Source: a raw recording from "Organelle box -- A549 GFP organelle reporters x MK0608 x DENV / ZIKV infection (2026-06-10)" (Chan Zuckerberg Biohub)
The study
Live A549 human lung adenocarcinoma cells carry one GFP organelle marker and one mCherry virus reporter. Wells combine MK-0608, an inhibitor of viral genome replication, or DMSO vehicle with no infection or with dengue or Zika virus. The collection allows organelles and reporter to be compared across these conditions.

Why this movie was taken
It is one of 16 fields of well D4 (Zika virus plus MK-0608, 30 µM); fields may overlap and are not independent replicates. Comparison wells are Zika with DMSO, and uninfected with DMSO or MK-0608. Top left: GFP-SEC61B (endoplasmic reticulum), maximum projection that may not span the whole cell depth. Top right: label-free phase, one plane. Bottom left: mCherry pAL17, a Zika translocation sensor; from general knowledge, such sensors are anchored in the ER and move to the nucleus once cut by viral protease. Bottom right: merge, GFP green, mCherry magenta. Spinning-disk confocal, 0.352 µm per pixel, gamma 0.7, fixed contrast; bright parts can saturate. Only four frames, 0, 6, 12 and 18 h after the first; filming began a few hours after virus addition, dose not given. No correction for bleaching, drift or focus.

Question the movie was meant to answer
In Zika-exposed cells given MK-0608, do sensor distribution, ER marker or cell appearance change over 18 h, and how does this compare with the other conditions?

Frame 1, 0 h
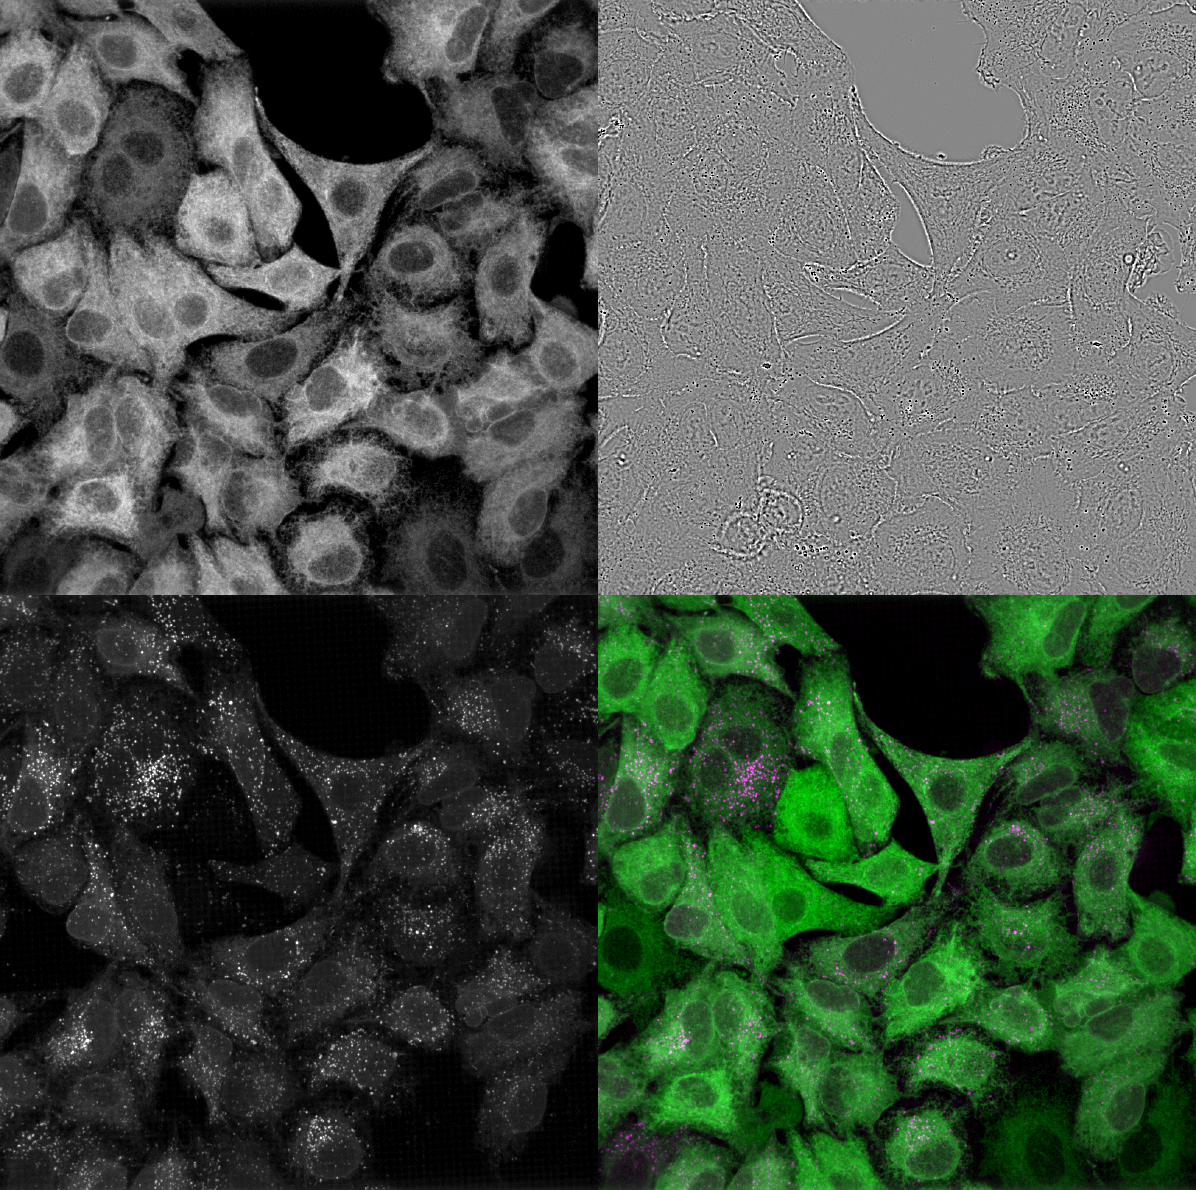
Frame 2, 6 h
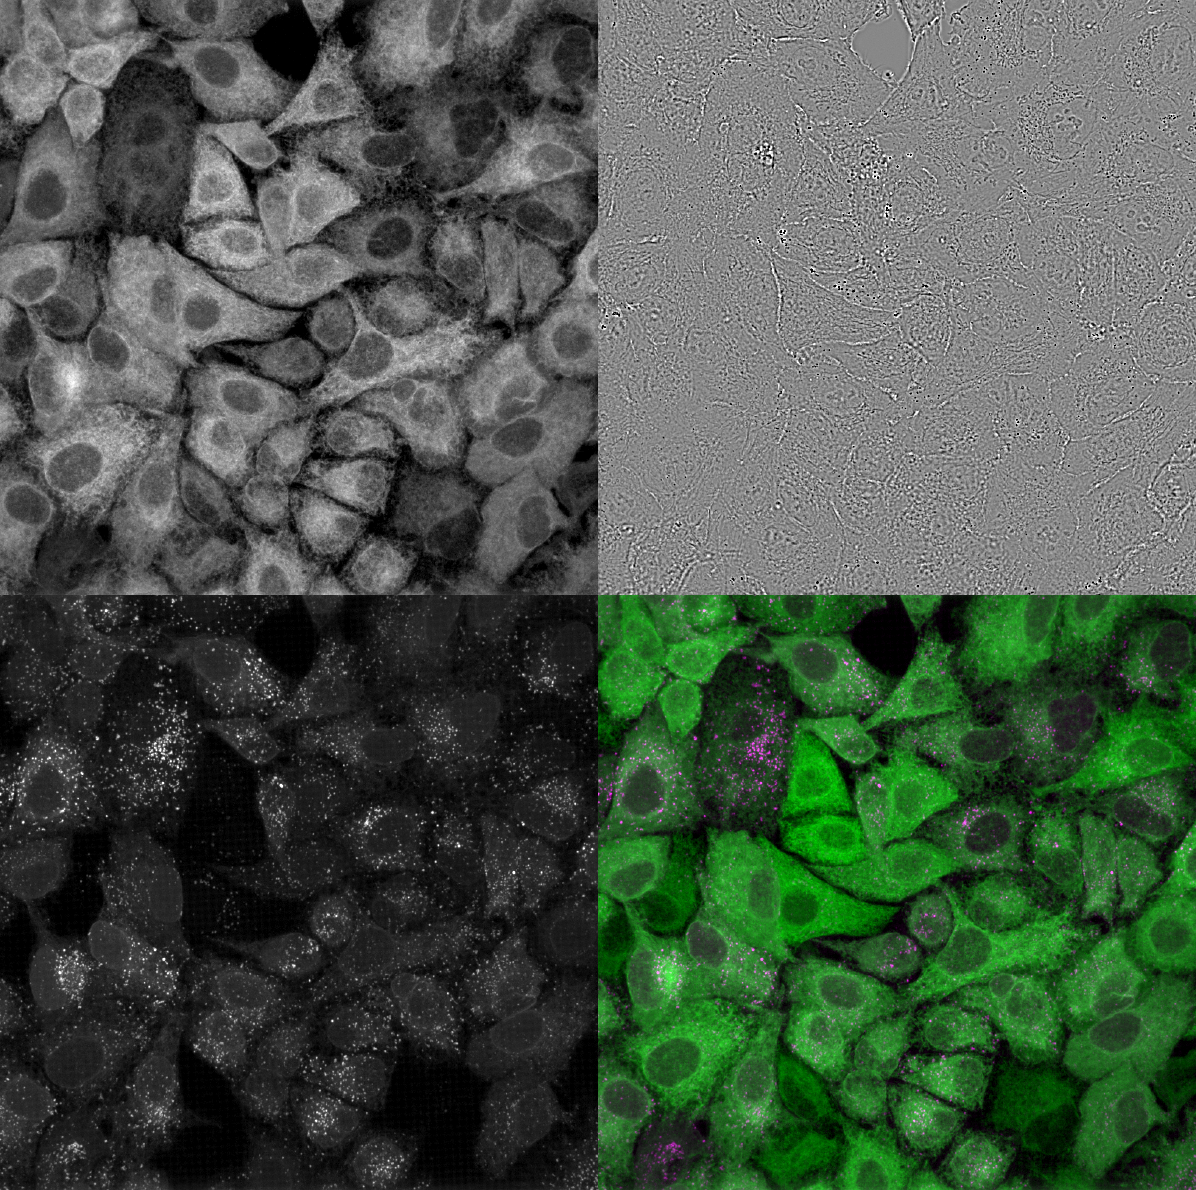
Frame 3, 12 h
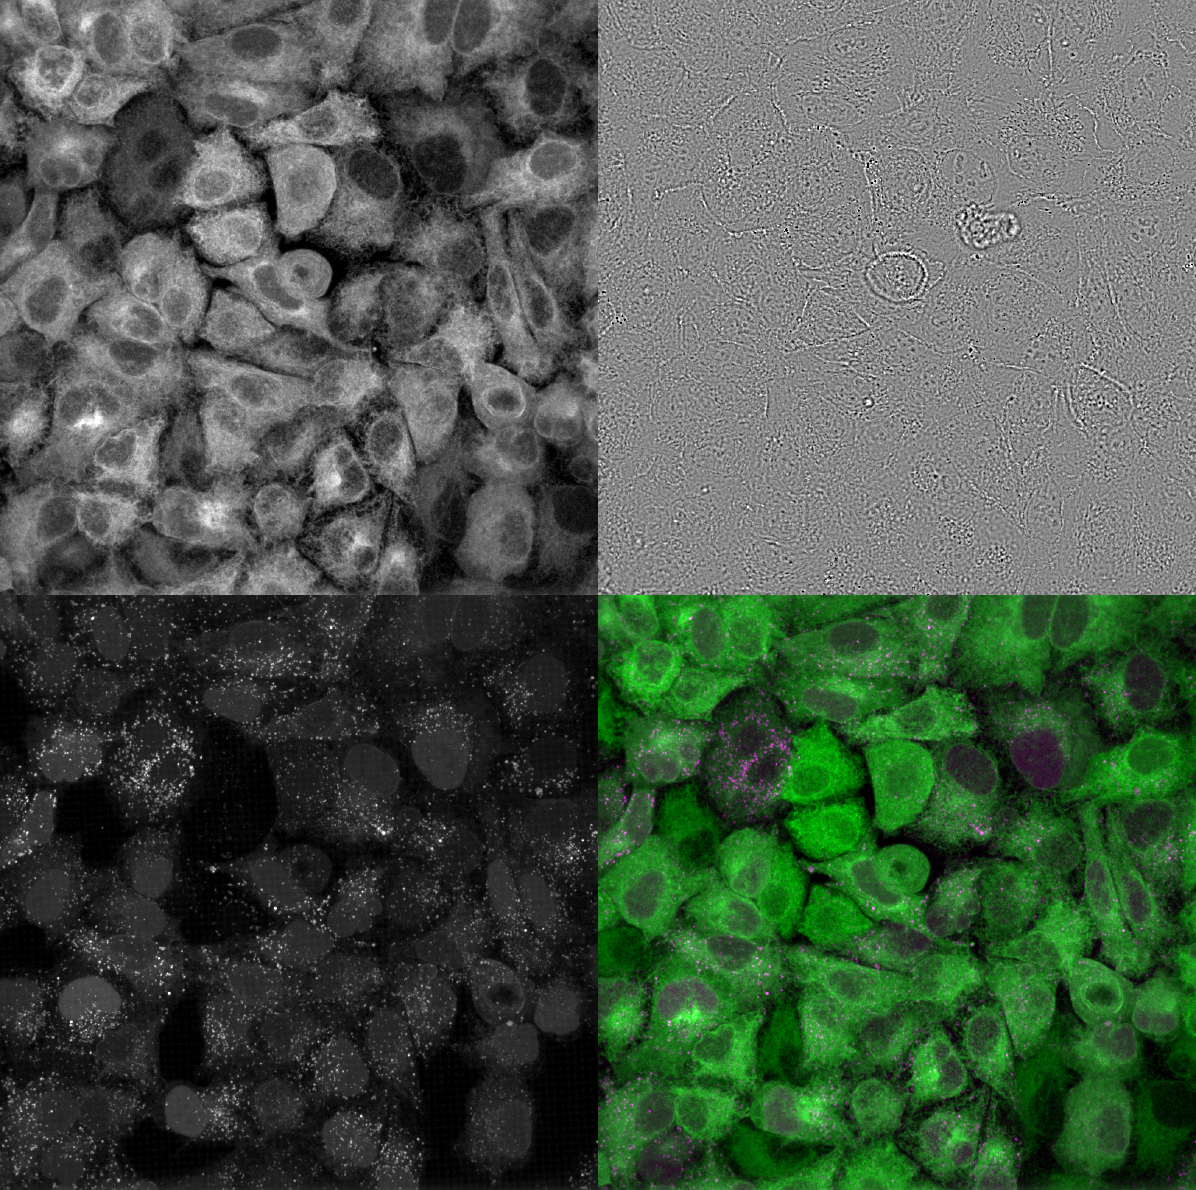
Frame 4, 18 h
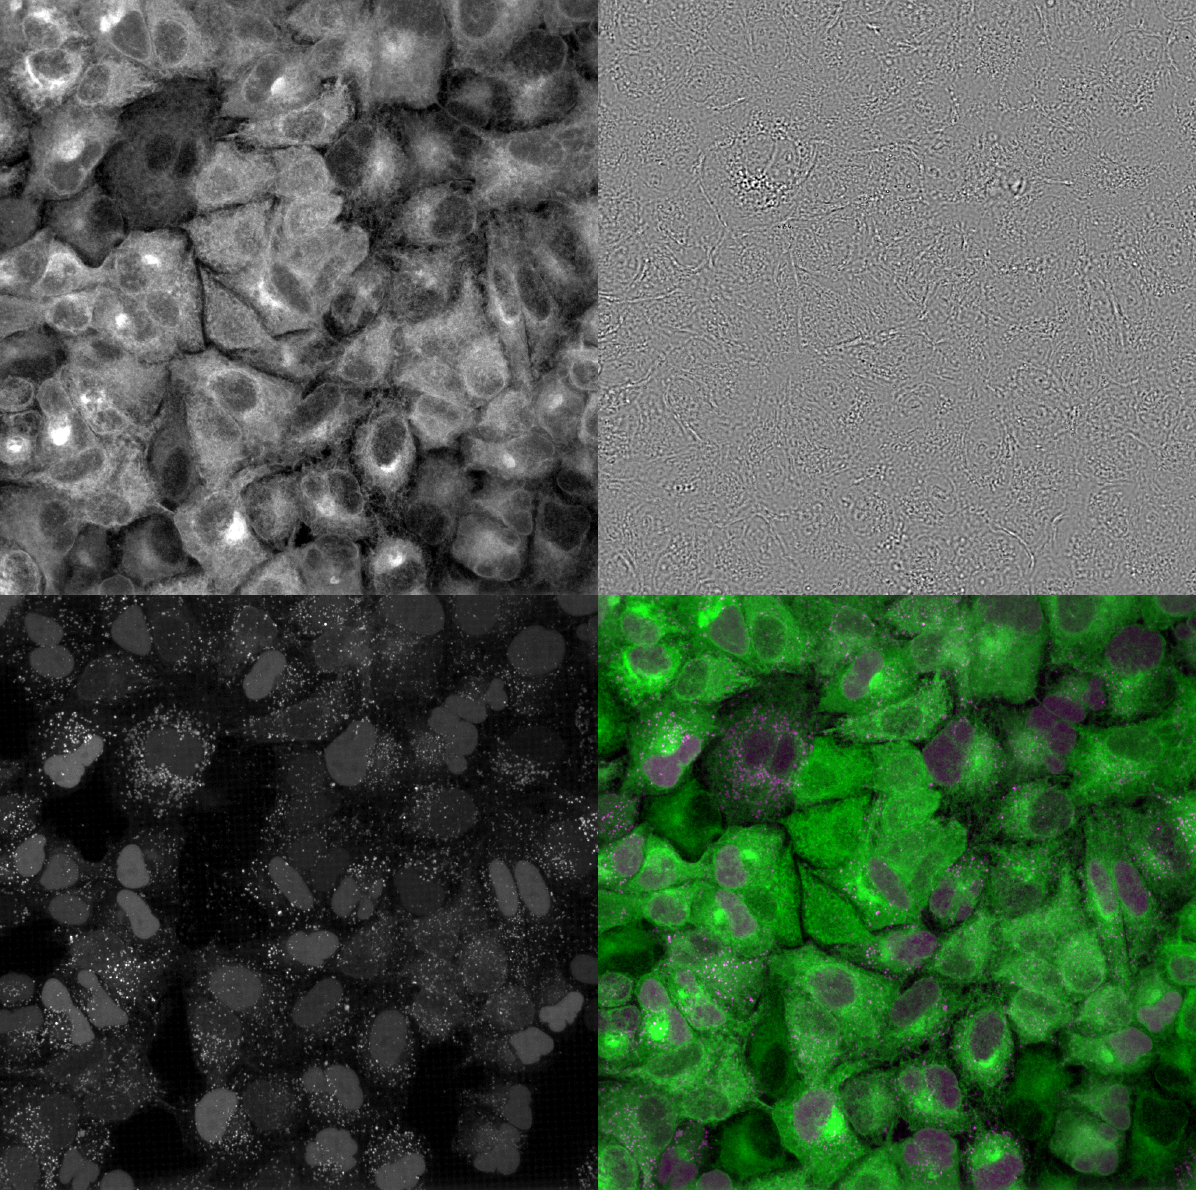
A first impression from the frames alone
Late, steep and fairly synchronous switch under MK-0608 instead of a uniformly weakened response. Frames: the sampled median nucleus-to-cytoplasm sensor ratio barely moves for 12 h (about 0.8, 1.0, 1.1), then reaches 2.8 at 18 h, and cells without an ER mass at 12 h have dense ones 6 h later. Established knowledge: a chain-terminating nucleoside would be expected to lower the rate of RNA synthesis. Inference: a lower rate combined with a positive-feedback or threshold step could give a delay followed by a near-normal switch. Falling levels of active drug, a second wave of infection, or a nonlinear sensor readout could look the same. The difference matters because a delay and a reduced plateau imply different things about drug escape.

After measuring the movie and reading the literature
Antiviral drug well shows delayed Zika protease-sensor signal
In the one drug-treated Zika well, the infection sensor fills cell nuclei roughly 7 to 11 hours later than in the one untreated Zika well, but the rise has begun in some cells by 12 h, differs widely between cells, and is not shown to be steeper than in untreated cells.

What cannot be tested comes first. Cause, aligned single-cell slope and plateau are out of reach: one well per condition, unknown virus dose, four frames six hours apart, and no plateau under drug.

The Zika sensor is thought to leave the endoplasmic reticulum for the nucleus when viral protease cuts it (general knowledge). The first reader saw a late, steep, fairly synchronous switch under MK-0608 after 12 flat hours.

The lateness is seen. Nuclei clearly brighter than cytoplasm (ratio above 2) go from 0/21 at 6 h to 8/30 at 12 h and 28/43 at 18 h in this movie, and 0/23, 8/29, 30/46 in a second field of the well. Both vehicle-treated Zika fields are well under way at 6 h (13/24 and 12/32); uninfected fields stay low (5/197 over all frames). The delay is about 7-11 h, with wide intervals. Bleaching, focus and saturation would not single out infected wells. The sensor panel's projection is not stated, and the GFP projection may miss depth, so absolute values and ER scores are less safe than the contrast between wells.

The rest is weaker. Not flat: a minority of cells has started by 12 h, although the area measure hardly moves and one ratio definition gives p=0.10 in the main movie. The cited cell already has a filled sensor nucleus at 12 h; only its ER channel is dark there. Not synchronous: 15/43 and 16/46 nuclei are still below a ratio of 2 at 18 h, and the spread equals vehicle-treated infection at 12 h. Not specially steep: the largest step is 0.71-1.02 of the vehicle step, intervals 0.33-1.72, so a reduced slope is not excluded and an equal one is not shown. The ratio also exaggerates the step because cytoplasm dims.

So a delay survives, and the 'switch instead of a weakened response' is untested for slope and unneeded. One measurement argues against a near-normal late state: at matched sensor level, dense ER masses are found in 11/60 drug cells at 18 h versus 17/28 vehicle cells at 6 h and 22/50 at 12 h; crowding and a crude score may cause this.

Partial inhibition of viral RNA synthesis is the simplest cause. The drug is a known Zika polymerase inhibitor (PMC4862633), and this sensor type lags and then climbs (PMC9640912). Lower virus input, loss of active drug and reinfection remain open. The new part is small: an expected delay, seen live in one well.

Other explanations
Probabilities overlap. 1) Lower virus input per cell or later effective infection in well D4, no drug effect: same delay; no test available; 15-20%. 2) Drug loses activity after some hours: late start; untestable; 10-15%. 3) Second-round infection or spread: some cells already filled at 12 h and switching cells lie across the field, but virus counts are absent; about 10%. 4) Nonlinear readout: N/C divides by a falling cytoplasm (0.045 -> 0.032); median nuclear signal rises 1.7-fold while N/C rises 2.4-fold from 12 to 18 h; shown to explain part of the apparent steepness. 5) Drug-specific threshold or feedback switch: DMSO steps are as large or larger and spread as wide; under 10%. 6) Imaging artefact: uninfected wells do not rise; under 3%.

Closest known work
Nearest opened: PMC4862633 (passages), 7DMA = MK-0608 inhibits Zika in Vero cells; RNA production starts 10-12 h after infection, drug can be added until about 10 h without much loss. Same drug and virus, bulk readouts. PMC9640912 (passages): same kind of ER-anchored, protease-released nuclear sensor with dengue in U2OS; start about 8 h, half-maximum about 14 h, linear rise, ER brightening correlated; no drug arm in passages read. PMC10627821 (passages): replication rate varies between cells and late start must be separated from slow replication; EMCV. PMC10754076 (abstract; opened but keywords had no match): flavivirus gathers ER into perinuclear compartments. Not opened: PMC8100109, PMC9382109. Left as new: only the live sensor delay for Zika with MK-0608 in A549, and possibly the ER-versus-sensor mismatch; not found in a limited search.

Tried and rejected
GFP-only segmentation missed most nuclei, replaced. ER area over frame median was dominated by bright cells and did not separate conditions. The point-based N/C has an uninfected 95th percentile of 3.18, so hand-matched ratios are not used as thresholds. Hand-matched pairs (26, 27, 22, 23 cells) were chosen by eye; median 6-h nuclear gain MK 0.048 and 0.047, DMSO 0.081 and 0.026, so DMSO fields disagree and this cannot settle slope. Correlation of 12 h level with later rise: 0.70 in main, 0.13 (n.s.) in the second field, not claimed. My first draft gave one figure, 'about 9 h', and 'similar slope'; bootstrap shows a range and does not establish equal slope. The crowding control for the ER score was not run. Tracking 0-18 h not attempted. Two targeted antiviral-kinetics searches found nothing closer.

